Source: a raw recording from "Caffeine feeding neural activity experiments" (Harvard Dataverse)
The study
Five starved, tethered adult female Drosophila were imaged in 4-min trials before, during and after drinking sucrose alone (one fly) or sucrose with 8 or 40 mg/ml caffeine, to record neural activity and behaviour together.

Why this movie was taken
It is the feeding trial of the sucrose-only control fly, starved 21-23 h. The ball is lowered and a glass needle offers 8 mg/ml sucrose; ingestion times are not logged. Top left: two-photon cross-section of the cervical connective (axons between brain and nerve cord), dorsal up (inferred), paired giant fibres at the dorsal midline; green pan-neuronal GCaMP6f (calcium), magenta tdTomato (anatomy), not motion-corrected. Top right: GCaMP dF/F, motion-corrected, so outlines can differ: black 0 or less, blue 40%, red 100%, orange 200%, yellow 300%, white 400% or more. Baseline is this trial's dim frames; residual motion can mimic signal, mainly at edges. Bottom: synchronised side camera, head right, scale unknown. 243 frames, 0.986 s each, 0-239.5 s; 0.48 µm/px across. Each frame averages 16 scans, and fast leg movements blur.

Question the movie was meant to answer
Does calcium signal in the connective change during the trial when sucrose is offered, where and when, and how does it relate to the fly's visible behaviour?

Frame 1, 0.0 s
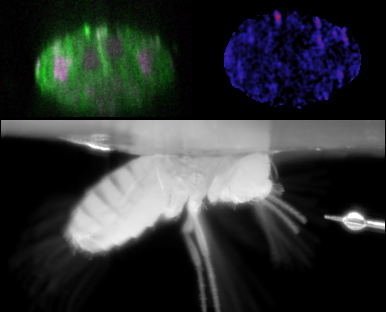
The cervical connective is the fly's main neural cable between brain and nerve cord, seen here in cross-section. Descending axons carry commands to motor circuits for legs, wings and abdomen, while ascending axons report movement, touch, leg taste and body state to the brain. Pan-neuronal GCaMP6f brightens as calcium rises with firing, so each spot pools one or more axons. The large, paired round profiles flanking the dorsal midline, dimmer in GCaMP than their surroundings and moderately richer in tdTomato, are probably the giant fibres, which serve fast escape in other work (PMC12115834). The strongest tdTomato profiles are a separate, more lateral pair.

The experiment asks how this traffic changes when a starved fly meets sugar. In other work, hunger amplifies the circuit that links sweet taste to proboscis extension (PMC9292995).

At the start the fly has not reached the food: the needle sits ahead of the head, and no extended proboscis is visible. With no ball underfoot, its fore and hind legs sweep in wide fans of blur while one pair, probably the middle legs, hangs fairly still. Yet most of the connective stays below about 40% dF/F, with a small dorsal spot near 80% and dorsolateral and lateral spots near 50%; those near the edge could be residual motion. This is an active, unfed state with low connective calcium relative to this trial's baseline.

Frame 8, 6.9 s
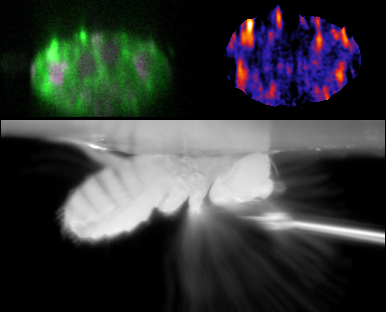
The fly switches into vigorous flailing, and bilateral sets of axons in its connective become active before the sugar could plausibly be the cause. Within the first second the middle legs join the sweep and calcium rises to about 100-200% dF/F in paired dorsolateral, lateral and ventrolateral patches, while the needle is still well ahead of the head. The signal eases around 4-5 s, when the middle legs sweep more narrowly, then climbs again by 6.9 s as the legs fan out widely and the abdomen lifts. One dorsolateral patch then exceeds 300%, and raw GCaMP brightens there too, so residual motion is unlikely to explain it all.

This loose match suggests leg-movement traffic, probably descending drive, ascending feedback or both. The probable giant fibres stay dim, so this does not look like giant-fibre escape.

The needle reaches beneath the head at 6.9 s, but no proboscis extension or drinking is visible. Its approach, or leg contact, could contribute to the second rise.

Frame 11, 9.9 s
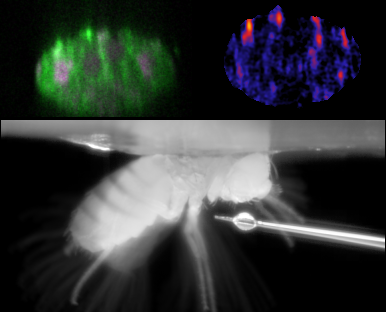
The fly winds down from the flailing bout, and calcium drops across its connective without going silent. At 7.9 s calcium is still high as the raised abdomen swings down. By 8.9 s the middle legs hang almost still and lateral axons are fading, fastest on one side. By 9.9 s lateral and ventrolateral patches have fallen to roughly 55-100% dF/F, a third to a little over half of their 7.9 s level, and raw GCaMP has dimmed at the lateral edge too. This strengthens the link to vigorous leg or abdomen movement, though not its direction of travel.

The strongest dorsolateral patch has also about halved, to near 200%, while the spot near the dorsal midline keeps about two-thirds of its level, near 140%. The groups therefore do not separate cleanly here; the dorsal and dorsolateral axons mainly started higher. GCaMP6f usually decays within about a second, so the remaining signal probably means continued firing, perhaps with the hind-leg sweeps, smaller foreleg movements and another abdominal swing at 9.9 s; residual motion may add to the edge spots.

The sucrose drop now sits just below the head, with no visible proboscis extension, so drinking does not explain the quieting. Leg contact with the needle could, as could a spontaneous pause.

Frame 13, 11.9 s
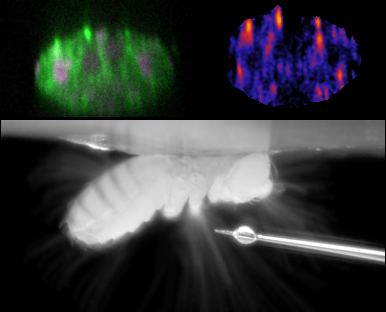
The fly starts flailing again, and the axons that had dimmed in the pause brighten with it. By 10.9 s the middle legs are sweeping and the abdomen is swinging, while lateral patches on both sides return to about 110-150% dF/F and ventrolateral ones to about 85%, along with more dorsal columns beside the midline. At 11.9 s all the legs fan out and the abdomen is raised, yet calcium is no higher than at 10.9 s, so it does not simply scale with sweep width. This second stop-and-restart strengthens the link to leg or abdomen movement, but one-second frames cannot show whether command or feedback comes first.

The dorsolateral axons stayed near 200% through both pause and restart, and the spot near the dorsal midline dipped only moderately before returning to about 200%. They are therefore not tied to the middle legs alone; they may carry a more lasting motor or arousal state.

The needle drops away from the head as flailing resumes, so losing leg contact could have helped trigger it, though no contact is clear. No proboscis extension is visible, and the probable giant fibres stay dim.

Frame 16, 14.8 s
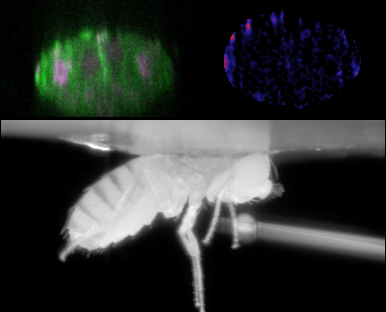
The fly stops moving all its legs, and almost the whole connective falls quiet with them. During the 12.9 s frame the middle legs come to hang beneath the body and the other sweeps thin out, while calcium stays high and one dorsolateral patch reaches about 300-400% dF/F. By 13.9 s every visible leg is sharply resolved and most axons are below 40%; the dorsolateral spot lingers, then shrinks to about 100% by 14.8 s. This lag fits GCaMP6f decay after firing drops. The remaining lateral-edge spots could be residual motion.

In the first pause, when the hind legs kept sweeping, dorsolateral axons stayed active; here they fade too, so they more likely track continuing leg movement than the lasting arousal state I suggested.

The needle rises only after the fly has largely stopped, so that approach did not trigger the stop. A foreleg overlaps the drop, and sweet taste on the tarsi can halt hungry flies in other work, but contact is uncertain and the proboscis is not visibly extended.

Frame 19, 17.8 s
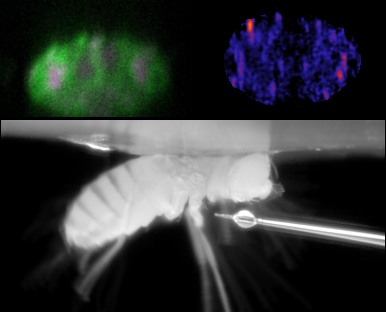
The fly holds completely still for about another second, then flails again, and its axons follow with a weaker calcium rise than in earlier bouts. At 15.8 s no leg shifts and almost the whole connective is below 40%, so the dorsolateral axons have now gone quiet too. By 16.8 s all the legs are sweeping, and a dorsolateral spot returns to about 110% as low signal spreads widely. The raw axon columns smear together, so movement of the connective may dilute narrow peaks or fake some diffuse signal.

At 17.8 s the middle legs slow to a narrow swing while fore and hind legs continue. Dorsolateral signal strengthens to about 160%, and small lateral patches reach about 100% on one side and 60% on the other, so lateral axons do not track middle-leg sweep alone.

The needle already sits steady below the head before this restart, so its approach is not the immediate trigger. With the drop this close and no visible proboscis extension, the fly probably has not started drinking; the restart may be spontaneous.

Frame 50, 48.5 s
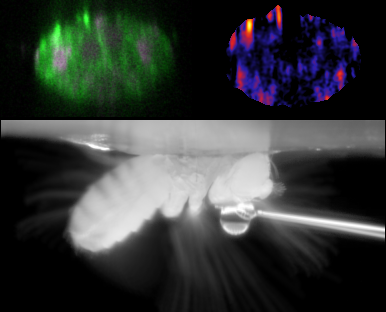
The fly keeps alternating between flailing and rest, and connective calcium follows with no distinct sucrose response yet. The restarted bout builds to a peak at 21.8 s, when one dorsolateral patch nears 400% and lateral and ventrolateral axons reach about 100-190%, and it runs on with repeated abdominal swings to 31.7 s. From 32.7 to 34.6 s the fly is still, and nearly all axons are below 40%, apart from lateral-edge and faint ventral spots. Its forelegs reach forward and overlap the needle shaft, so a foothold could help hold it still, but contact is unproven.

Flailing returns at 35.6 s and its axons with it, then almost stops at 38.6 s, when the abdomen and forelegs move modestly while a middle leg hangs still. Dorsolateral, lateral and ventrolateral signal falls together to about half or less, and only the spot beside the dorsal midline holds most of its level. Full flailing is back by 40.6 s with the broader pattern.

The drop is enlarged at 42.6 s, and by 47.5 s it has been raised against or very near the mouthparts, all during flailing. Dorsolateral signal reaches about 300% at 48.5 s, with raw GCaMP brightening too, but it was as strong at 21.8 s, before this approach. It therefore still looks like movement traffic. Taste could contribute, but proboscis extension and swallowing are not visible, and the probable giant fibres stay dim.

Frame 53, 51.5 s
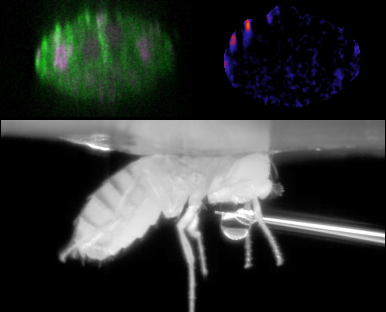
The fly stops flailing again, and its connective falls quiet in the same order as at 14.8 s. At 49.5 s all the legs still sweep, with dorsolateral, lateral and ventrolateral axons active. Limb blur thins during the 50.5 s frame as the legs settle, and ventrolateral signal is already fading while dorsolateral patches remain near 300%. By 51.5 s every visible leg is still and nearly all axons are below 40%; only dorsolateral and lateral spots on one side stay near 100-200%. This repeated order suggests the dorsolateral axons fire longer or lose calcium more slowly, though residual motion may contribute at the edge.

The drop came close to the mouth before this stop, so taste or touch could have triggered it, but earlier pauses looked the same. A clear gap now separates the head from the drop, and no extended proboscis bridges it, so the fly is not visibly drinking. The forelegs hang across the needle and drop, but tarsal contact with the sugar remains unproven.

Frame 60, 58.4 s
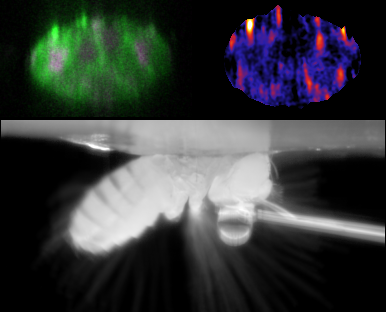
The fly holds still for several seconds, then flails again, and its axons are recruited progressively instead of all at once. From 51.5 to 53.4 s no leg shifts, yet the dorsolateral spot stays near 140% for another second before fading, which favours firing that tapers off over calcium clearance alone. By 55.4 s only small lateral-edge spots remain on both sides. They vanish once the legs move, so they may be rest-active axons or a position shift of the connective; in recordings of descending axons alone, some rest-encoding axons do lie at the lateral extremities (PMC9605690).

All the legs sweep at 56.4 s, while calcium rises only weakly except at one dorsolateral edge. By 57.4 s dorsal and lateral patches reach about 70-100%, dorsolateral ones 160-190% and ventrolateral ones only 60-70%. By 58.4 s the signal is broader, with one dorsolateral spot near 400%. Raw GCaMP brightens there too, though smearing of the raw columns could add to the diffuse part.

The drop is enlarged as the bout begins but comes up against or very near the mouthparts only at 58.4 s, so taste at the mouth did not trigger the restart, although a disturbance from the needle could have. Drinking is still not visible.

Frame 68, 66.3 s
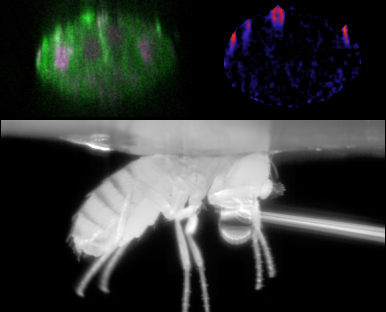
The fly pauses only its middle legs, flails again for several seconds, then stops completely, all with the sucrose drop held against or very near its mouthparts. At 59.4 s the middle legs hang almost still while fore and hind legs keep moving. Dorsolateral axons fall most, to about a quarter or two-fifths of their 58.4 s peak, while lateral and ventrolateral axons keep about two-thirds or more and the spot beside the dorsal midline does not fall. That is not the order seen at full stops, so the dorsolateral axons do not always outlast the others. All groups are active again by 61.4 s. The drop alone therefore does not stop flailing promptly.

At 65.3 s the legs are settling while calcium is still high; by 66.3 s every leg is still and most axons are below 40%. The dorsal spot beside the midline, however, stays near 90% and broadens as a second, adjacent column brightens beside it. Raw GCaMP is bright there while tdTomato is steady, which favours real calcium. It could be slow decay, or sustained firing, perhaps linked to taste or feeding; one resting frame cannot decide. The probable giant fibres stay dim. Drinking is possible, but the proboscis cannot be made out and the drop has not clearly shrunk.

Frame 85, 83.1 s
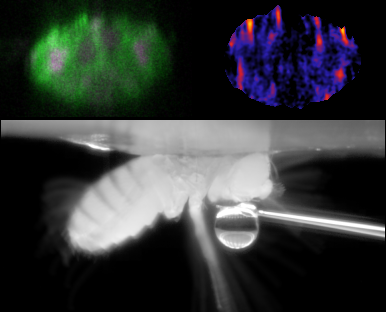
The fly keeps cycling between rest and flailing with the sucrose drop at or very near its mouthparts, and a pair of dorsal columns lights up for a second time at rest. By 68.3 s the legs are still and the first dorsal rest signal has gone although the drop has hardly moved, so continuous contact with sugar does not sustain it.

All the legs flail at 72.2 s, bringing back dorsal and lateral patches on both sides, stronger by 75.2 s. The legs stop completely at 78.2 s, and most axons fall below 40%. A second later, with every leg still, the two adjacent dorsal columns rise again, to roughly 130% and 90%, with dorsolateral edge spots near 70-100% as well. A rise during stillness cannot be slow decay; it favours brief firing, perhaps about posture, mouthpart or gut activity, though no proboscis is visible and a shift of the connective could add to it. The pair is weaker at 80.2 s as the legs start moving.

The drop is enlarged at 81.2 s, presumably by added solution, so its size cannot gauge intake. By 83.1 s flailing is back, with hind legs sweeping, and lateral and ventrolateral axons reactivate although the middle legs swing little. These axons probably reflect the vigour or coordination of the whole bout, not one leg pair, though smeared raw columns may add diffuse signal. Drinking is still not visible.

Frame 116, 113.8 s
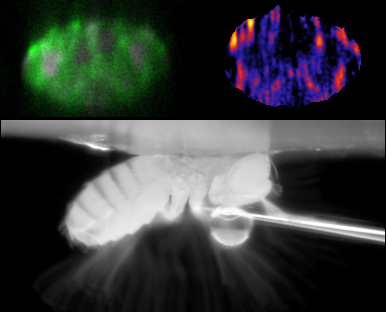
The fly goes on alternating rest and flailing, and its broad connective pattern still follows movement, but a dorsal pair of axon groups now fires strongly with the legs almost at rest. At 88.1 s every visible leg is still and nearly all axons are quiet, although the drop sits against or very near the mouthparts; sugar this close evokes no sustained, widespread response.

After another bout, the legs settle from 94.0 s. As other axons fade, two adjacent columns beside the dorsal midline climb to nearly 300% and over 200% at 95.0-96.0 s, then sink to about 60% by 98.0 s while the fly stays still. Raw GCaMP there brightens strongly while tdTomato stays steady, so this is probably real calcium. No extended proboscis is visible and the drop does not shrink. It could signal stopping, posture, or a mouthpart or gut event too small to see.

Legs are sweeping again at 99.0 s before the broad pattern builds at 100-103 s, and at 103.9 s a dorsolateral patch is still near 300% although the hind legs have nearly stopped; both fit calcium lagging movement. After a short rest, flailing resumes at 106.9 s and dorsal, lateral and ventrolateral axons are active on both sides through 113.8 s. The drop shifts ahead of the mouth at about 108-111 s, then returns. The fly may have kicked the needle, or the experimenter moved it. Drinking is still not visible.

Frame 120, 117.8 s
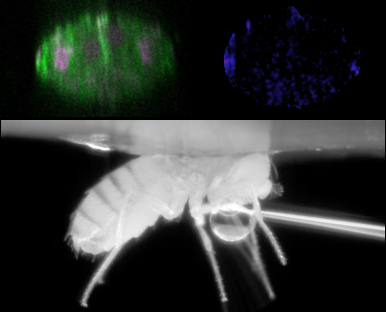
The fly ends its flailing bout, and its connective falls quiet in the familiar order. As leg sweeps thin at 114.8 s, ventrolateral signal is already weakening, more on one side than the other. By 115.8 s the hind legs are still and most axons are below 40%, while one dorsolateral patch remains near 200%; a second later it too has largely faded, as tapering firing plus GCaMP6f decay would produce.

One leg, probably a middle leg, still swings near the drop at 116.8 and 117.8 s, yet almost no axons light up. The broad pattern therefore probably needs vigorous movement of several legs, or its associated drive, rather than any leg movement. Small lateral-edge signals could again be residual motion.

The columns beside the dorsal midline also go quiet here, below about 20% by 116.8 s, so unlike the previous long rest this stop brings no dorsal signal. That signal is therefore not a fixed part of stopping.

The drop stayed near the mouthparts before and after the stop, so its approach is not the trigger; drinking remains unseen.

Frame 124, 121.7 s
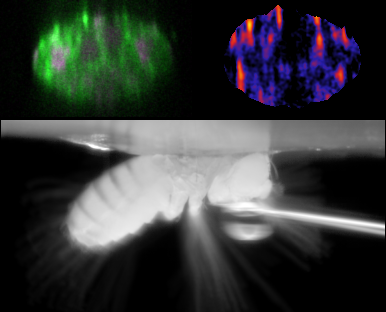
After about a second of complete stillness the fly flails again, and its axon groups switch on together, on both sides. At 118.8 s all visible legs are still and the interior of the connective is near baseline, so no build-up of calcium lasting seconds precedes the bout. Movement begins during the 119.8 s frame, when leg outlines remain within the blur and calcium shows only a faint, diffuse rise. By 120.7 s paired dorsal, dorsolateral and lateral patches reach about 70-145% dF/F and ventrolateral ones about 55-70%, all strengthening by 121.7 s, when ventrolateral signal is still only about 80%. The weak first frame probably mixes rest, movement and GCaMP6f rise, which may also explain part of the progressive recruitment I described at 58.4 s. Joint onset but staggered offset suggests the dorsolateral axons differ mainly in how strongly and how long they fire.

The lateral-edge signals again fade as movement begins, fitting rest-active axons or a shift of the connective. The drop was already near the mouthparts, so its approach did not trigger this bout; the probable giant fibres stay dim and drinking remains unseen.

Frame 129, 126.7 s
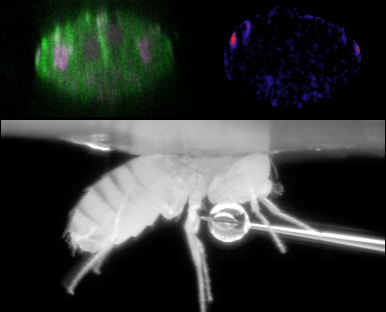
The fly ends another flailing bout, and its connective falls quiet within about two seconds, ventrolateral axons first. Dorsal, lateral and ventrolateral patches stay active on both sides through 123.7 s while all the legs sweep. At 124.7 s the hind legs have nearly settled and lateral and ventrolateral signal is fading; by 125.7 s almost every leg is still and mainly dorsolateral and lateral-edge spots remain, and these drop to about 100% or less by 126.7 s.

The edge spots on both sides brighten as the legs settle, then fade while the fly stays still. That argues against steadily rest-active axons, as I suggested earlier, and leaves brief firing around stopping or a shift of the connective.

One foreleg comes to rest across the needle shaft, apparently touching it, so a foothold may help hold the fly still, though it could equally follow the stop. The drop sits at or just below the mouthparts, but no extended proboscis is visible, and the quiet connective shows no broad sucrose response.

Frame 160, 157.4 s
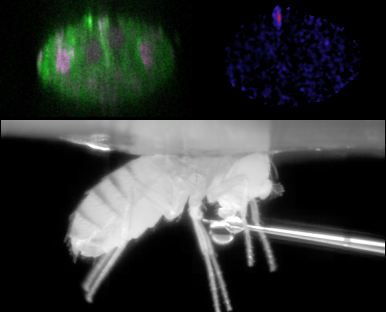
The fly settles into its longest rest and then appears to drink: it extends its proboscis onto the sucrose while its connective stays largely quiet. From 126.7 to 145.5 s its legs barely move, apart from one brief sweep at 134.6 s, and the drop rests against the mouthparts with little size change; only a dorsolateral edge spot stays near 60-100%. Stillness thus comes well before the proboscis. At 146.5 s the proboscis comes down as the foreleg that overlay the needle shaft swings off it, so a foothold there is not needed for stillness. The drop then shrinks steadily until about 151.4 s, to a little under two-thirds of its width, roughly a quarter of its volume if spherical, and stays there with the labellum on it. Ingestion is the likeliest cause, though the needle could have withdrawn some. A second lobe from 156.4 s suggests added solution.

In other work, sweet taste reaches proboscis motor neurons through a local brain circuit (PMC9292995), so feeding need not recruit many connective axons. The dorsal spot beside the midline reaches only about 60% as the drop shrinks and is near baseline from 152.4 to 155.4 s, with the proboscis still extended. It climbs to about 80% at 156.4-157.4 s, just as the legs briefly sweep, so movement explains it at least as well as feeding. The dorsolateral edge signal fades as the proboscis extends.

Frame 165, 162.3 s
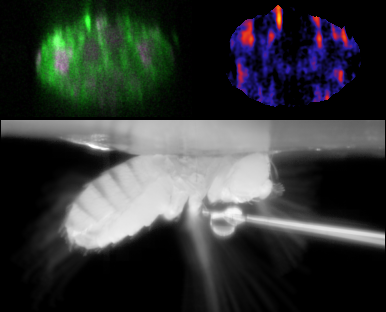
The fly breaks off its apparent drink and returns to flailing, bringing its movement-related axons back on. At 158.3 s the legs are already sweeping while the proboscis still reaches the drop, and calcium is only faintly raised outside the dorsal spot. The proboscis shortens at 159.3 s and is withdrawn by 160.3 s, leaving a clear gap. Leg movement thus begins before full retraction, so losing the food did not start the bout. The drop barely changes, giving no evidence of much further intake.

Dorsal, lateral and ventrolateral patches appear on both sides by 159.3 s, then dorsolateral and lateral ones sharpen to about 100-200% dF/F, while the probable giant fibres stay dim.

The dorsal spot beside the midline climbs first, to roughly 200-300%, and stays bright after retraction, with strong raw GCaMP. That weakens my link to proboscis extension or swallowing itself; it may reflect arousal, a post-ingestive state or motor drive, though edge motion could contribute. The needle rises again only at 162.3 s.

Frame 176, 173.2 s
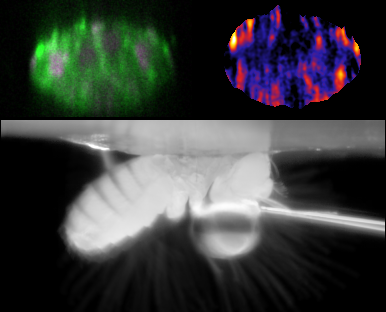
The fly stops, then restarts flailing without visibly feeding, and its connective switches from almost silent to broadly active. By 164.3 s every leg is still and calcium is near baseline throughout, with only faint dorsal and dorsolateral traces. The spot beside the dorsal midline fades too, then returns with flailing at 170-171 s, so it more likely follows movement than the post-ingestive state I suggested. The lateral edges also stay dark in this rest, which argues against axons that fire at every rest.

At 166.3 s faint blur around the still-sharp legs suggests movement is just beginning, about a second before the larger drop appears at 167.3 s, when the legs are already sweeping. A dorsolateral spot leads, at about 130%, and activity builds as middle legs go from narrow swings to full sweeps: small patches at 168.2-169.2 s, then bilateral dorsolateral, lateral and ventrolateral signal. By 173.2 s dorsolateral edge patches exceed 300%, with raw GCaMP bright there too, though edge motion may contribute.

The drop, now blurred by motion, reaches the mouthparts without calming the fly; recent intake may have reduced its feeding drive, but that is a guess.

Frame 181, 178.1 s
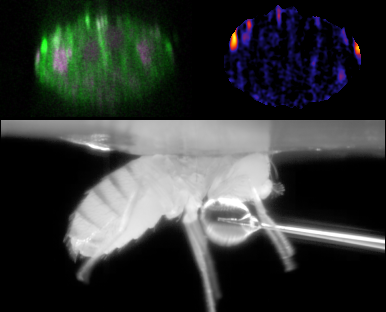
The fly ends another flailing bout, and its connective again falls quiet with lateral and ventrolateral axons leading, while the sucrose may now be going down. Leg sweeps narrow from 174.2 s, yet patches on both sides persist through 176.2 s. They fade at 177.2 s while the forelegs still sweep, and by 178.1 s, with the legs almost settled, most axons are below 40%. Dorsolateral edge spots on both sides stay near 200-300% and a small dorsal spot near 100%; raw GCaMP is bright at these places too, fitting longer firing or slow decay, though edge motion may contribute.

The drop shrinks steadily from about 175 s to roughly three-quarters of its width, or a little under half its volume if spherical, while at or very near the mouthparts. Drinking would fit, and if so it began before the legs stopped, against my guess of reduced feeding drive. But the proboscis is not clearly visible, and the needle may have withdrawn solution. No new axon group appears as the drop shrinks.

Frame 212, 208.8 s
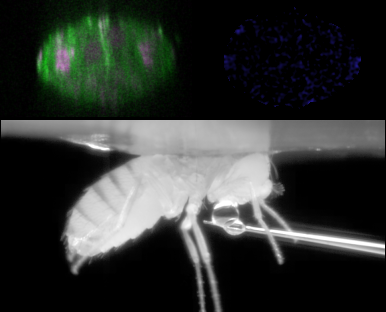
The fly loses most of the large drop, makes a second proboscis extension, flails once more, and then mostly rests with liquid bridging its mouthparts. With the legs still, the drop collapses between 179.1 and 180.1 s to a thin sheet between mouthparts and needle, through drinking, withdrawal or wetting of the body, while dorsolateral signal fades and no other axons light up. The legs sweep again at 181-182 s, and at 183.1-184.1 s the proboscis appears extended onto the small bead left on the needle. Leg movement overlaps it, so the dorsal signal near 90-100% and dorsolateral signal near 115-190% cannot be assigned to feeding. The proboscis is back by 185.1 s, and full flailing to 187.0 s drives dorsal axons above 200% and dorsolateral ones above 300%, with the familiar fade by 189.0 s.

The needle meets the mouthparts at about 194 s, and clear liquid bridges them to the bead from 196.0 s. Its neck narrows, then widens by 208.8 s, as intake followed by refilling could produce, but swallowing is not visible, and such a bridge need not mean proboscis extension. When the legs are still in this contact, as at 198.9 and 202.9-204.9 s, the connective stays below about 40%. Brief leg sweeps at about 197, 200-201 and 207 s raise the spot beside the dorsal midline to about 115-175% with only weak signal elsewhere, so the dorsal axons have a lower threshold for movement than the dorsolateral group now does.

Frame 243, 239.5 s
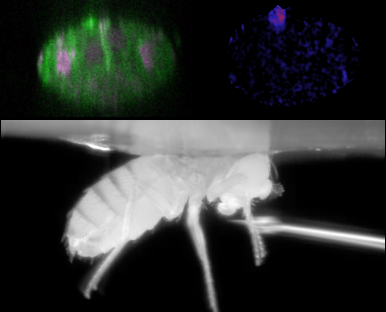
The fly flails once more in full, then rests to the end and extends its proboscis onto the needle a third time, while its connective stays almost silent. At 210.8-212.8 s all the legs sweep with liquid still bridging the mouthparts, and the dorsal spot reaches almost 200%, with dorsolateral signal near 100-130% and lateral and ventrolateral signal near 80%, weaker than in early bouts. By 213.8 s the legs have nearly settled and only the dorsal spot remains, near 130%; it fades by 215.7 s, as the familiar post-bout decay would.

Only small leg sweeps follow, at about 222 and 227 s, each with a dorsal rise of about 45%. The needle draws away, stretching and breaking the liquid bridge by about 227 s, then returns. From 235.5 to 237.5 s the proboscis reaches the bead with the legs still, yet every axon group stays near baseline, the dorsal spot included. At 238.5-239.5 s the needle withdraws while a rounded bulge, probably the labellum, still protrudes, and two adjacent dorsal columns rise to about 70%.

Proboscis extension on food therefore does not by itself recruit the dorsal axons. In other work some ascending neurons build up over trains of extensions rather than reporting single ones (PMC10076225), but this late rise could equally reflect losing the food, or edge motion. The probable giant fibres stay dim, and sucrose evokes no sustained, broad response.

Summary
The cervical connective carries motor commands down from the brain and sensory and body-state reports back up, so pan-neuronal GCaMP6f shows traffic in both directions. The tethered, starved fly alternated between flailing and rest. During vigorous bouts (6.9, 58.4, 83.1, 121.7, 173.2 s), dorsal, dorsolateral and lateral axons became active on both sides, typically at 100-200% dF/F with some dorsolateral patches above 300%, and ventrolateral axons at roughly 60-120%. When the legs stopped, most signal fell below 40% within about two seconds, usually ventrolateral first and dorsal or dorsolateral last. The probable giant fibres stayed near 10% on average, so this was not obviously giant-fibre escape.

Sucrose near the mouthparts did not reliably stop flailing. From 126 s the fly rested for about 30 s, and from 146.5 s it appeared to drink, with its proboscis on a drop that shrank until about 151 s and its connective mostly quiet. It withdrew and flailed again (160.3 s). It extended the proboscis onto the needle twice more, at 183-184 s amid leg movement and at 235.5-237.5 s at rest. After 188 s it mostly rested, with brief leg sweeps and one more full bout (210.8-212.8 s).

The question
The movie answers this partly. Connective calcium clearly changes, and its overall level closely tracks leg movement (correlation about 0.8 frame by frame). The broad bilateral changes begin before the needle arrives (first second) and recur with flailing (83.1, 121.7, 173.2, 211.8 s). Rest with sucrose near or touching the mouthparts is quiet (88.1, 198.9 s), as is proboscis extension onto the drop (152.4-155.4, 235.5-237.5 s), so neither evokes a sustained, broad response. A dorsal spot beside the midline rises with most leg movement, even brief sweeps (200, 207 s), and near the proboscis episodes only when the legs had moved or the needle was leaving (157.4, 183-184, 239.5 s). Its strongest rest signal (95-96 s) came with the drop at the mouth but no visible proboscis. Unlogged ingestion, one-second frames, edge motion and a single fly leave small feeding signals, direction of traffic and causation unresolved.

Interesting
1. Axon groups can rise together (120.7 s) but usually fade in order, with dorsolateral signal last (14.8, 51.5, 115.8, 178.1 s); the partial pause at 59.4 s breaks the rule. These axons may fire longer, perhaps for posture or stopping, or clear calcium more slowly. I am fairly confident of the order at full stops, not its cause. Faster imaging of descending-only and ascending-only driver lines would help.

2. Two adjacent dorsal columns sometimes light up almost alone while the legs are still or settling: near 300% and over 200% at 95-96 s, and weaker at 66.3, 79.2 and 239.5 s. Raw GCaMP brightens while tdTomato stays steady at 95-96 s, so real calcium is likely. A similar dorsal signal appears in this fly's trial 31 min later with no needle in view, so it need not report sugar. It could mark a postural, mouthpart or gut event. Recording these axons alone, with the proboscis and crop filmed at high speed, would test this.

3. Flailing fills most of the first 126 s but is brief and infrequent from 126 to 156 s and after 188 s, and late bouts recruit the dorsal spot more than dorsolateral axons. The first long rest precedes visible drinking, so intake cannot explain it; mouthpart contact, a foothold or fatigue could. In other work, sweet-sensing leg neurons projecting to the nerve cord suppress locomotion (PMC4762887). Compare dyed sucrose, water, a dry needle and no needle across many flies, scoring legs continuously.

